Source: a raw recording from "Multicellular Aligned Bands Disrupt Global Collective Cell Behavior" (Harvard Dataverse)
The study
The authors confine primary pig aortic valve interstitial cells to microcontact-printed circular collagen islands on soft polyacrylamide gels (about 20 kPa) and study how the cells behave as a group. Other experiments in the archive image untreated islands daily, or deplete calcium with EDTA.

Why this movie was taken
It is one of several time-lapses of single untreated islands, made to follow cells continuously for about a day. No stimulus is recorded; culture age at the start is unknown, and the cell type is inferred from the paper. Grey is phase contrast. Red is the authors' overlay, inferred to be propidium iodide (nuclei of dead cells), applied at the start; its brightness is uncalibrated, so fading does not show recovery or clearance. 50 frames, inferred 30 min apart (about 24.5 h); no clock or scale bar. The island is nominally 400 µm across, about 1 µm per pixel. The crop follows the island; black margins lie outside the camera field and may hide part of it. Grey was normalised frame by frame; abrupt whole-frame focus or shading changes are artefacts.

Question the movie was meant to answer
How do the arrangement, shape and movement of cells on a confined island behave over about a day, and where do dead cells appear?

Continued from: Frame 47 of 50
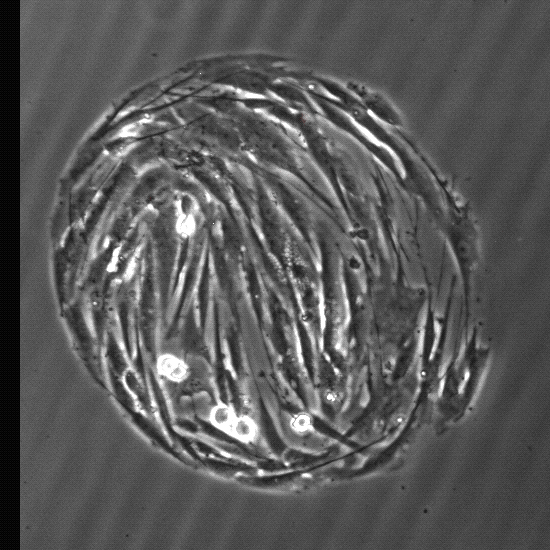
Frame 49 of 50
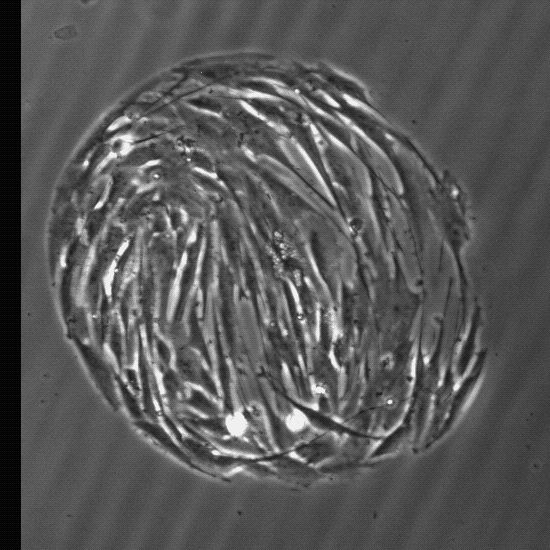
The island's interior cells finish some divisions while others stay rounded, and one doubtful pair now looks like two separate cells. The tightly pressed pair in the left lower interior is replaced by flattened, bright-edged cells within half an hour, supporting mitosis and fast respreading. In the pair to its right, one body becomes irregular and then flattens while the other stays round for the full hour; sister cells usually respread together, so two neighbours rounding independently now fits better than one division. The round cell near the bottom rim also stays round, perhaps delayed before anaphase or only loosely attached. The unequal fan-apex body narrows into a refractile strand, then small oval cells lie there, so division remains possible. In the right lower interior, cells beside an old faint propidium iodide trace draw into a bright cluster for one frame, then flatten. At the upper left, a tailed cell rounds up within its transverse bundle.

Along the rim, cells close the lower-right step into a smoother arc, while the right edge above it draws inward by about 10 µm and a bundle at the lower left separates into an offset step, so uneven pulling still moves the weak points. Propidium iodide shows no clear new death.

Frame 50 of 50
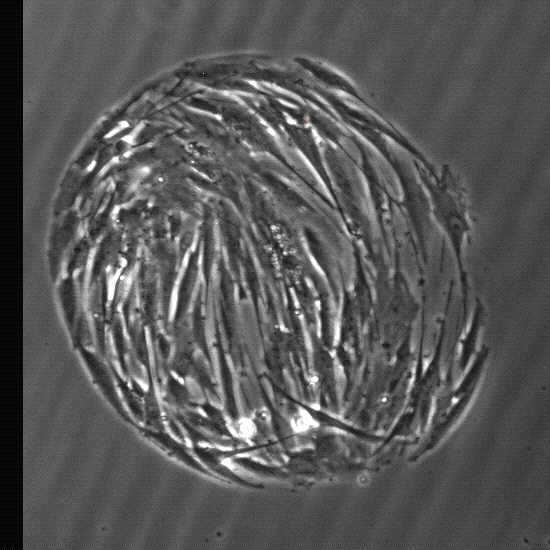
The island ends the day still crowded and dividing, with its fan, transverse domain and rim-aligned ring recognisable. In the lower interior, the round cell nearer the bottom rim stays round but gains a bright foot, while the one to its right becomes angular and internally lobed, probably respreading; neither forms a clear doublet, so division remains unproven in both. The tailed upper-left cell gives way to angular, bright-edged cells along its bundle, fitting brief rounding and respreading. At the fan's apex, the small oval cells are replaced by curved margins and granules, so blebbing or debris may accompany spreading there.

Along the bottom, a thin process loses roughly 75 µm of its visible right end, probably by retraction, while the dark spindle beside it extends the same way by about 25 µm. A spindle separates at the upper-right rim, reopening a step, so local sliding continues. Faint propidium iodide near the upper rim marks no clear new death, and its earlier dropout leaves late deaths unresolved.

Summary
Adhesive collagen confines the valve interstitial cells. Their spindle shape, contacts and probably actomyosin tension align much of the rim circumferentially, while the interior settles into a lengthwise fan meeting transverse cells. The island starts crowded, with broad central cells (0 h) that narrow into parallel strips by 3.5 h; the fan is clear by 9 h and persists to 24.5 h.

Cells within this pattern keep moving. From about 3 h, many swell, round, become two-lobed and respread within one to two hours, very likely dividing; others round without a clear doublet, and interphase cells that partly lose adhesion can round similarly [PMC10165398]. Rim cells slide and part locally: the bottom edge opens at about 16 h, shrinks by 18.5 h and is covered by 21 h, while other steps open and close until the end, when the right edge draws inward by about 20 µm over 3.5 h. The island does not rotate as a whole, but in the second half its interior turns slowly counterclockwise, by roughly 20°, past an almost fixed rim. Propidium iodide marks four dead nuclei at 0 h; the signal drops out by 10 h, as it does in other islands, and returns faintly from 12.5 h near the same four cells.

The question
The movie answers the arrangement, shape and movement part clearly for this one island, and the death part only partly. Cells stay elongated and mostly rim-aligned outside, with a fan and transverse domain inside (frames 1, 19, 43, 50). Movement is local sliding, slow interior drift past the rim (frames 26–50), rounding and respreading (frames 10–19, 39–46), and edge repair (frames 34–43). Dead nuclei lie near the upper rim (two), in the upper interior and in the lower interior (frame 1). No clear new one appears through frame 19; later deaths cannot be excluded, because the returned signal is far weaker. Four early deaths and one island cannot establish a spatial rule or force.

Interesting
1. The largest bottom gap opens where fan cells meet the rim steeply (frames 32–36). Misalignment may weaken cell cohesion or focus tension; in rat embryonic fibroblasts, radial alignment at a circular edge depends on contractility and cell-cell adhesion [PMC8478414]. The location is clear, the link a guess from one event. Test with orientation mapping and traction force microscopy across many islands, with myosin inhibition.

2. Probable daughters respread along their neighbours, so division preserves local order (frames 16–19, 39–40, 44–46). Strands left by rounding cells may help, as retraction fibres guide respreading elsewhere [PMC7614879], although neighbour crowding could suffice. I am fairly confident of realignment, not of its cause. Test with live chromatin and membrane markers, measuring daughter axes after laser-cutting retraction fibres or perturbing cadherins.

3. Dead cells act as passive tracers of shear. From frame 26 to 50 the remnant that began at the upper rim moves about 35° counterclockwise and the lower one nearly 20°, while the nucleus still at the upper rim hardly moves. Boundary adhesion may hold the rim while the interior creeps; one island cannot show whether the direction is typical. Test by tracking labelled nuclei on many islands.

4. One vesicle-filled cell, probably the same throughout, stays spread right of centre from frame 26 to frame 50 as neighbours remodel. Lipid storage, vacuolation or engulfed debris could explain it; its persistence makes rapid death unlikely. I am moderately sure of its identity, unsure of its contents. Test with lipid dyes, lysosomal markers and labelled dead cells.

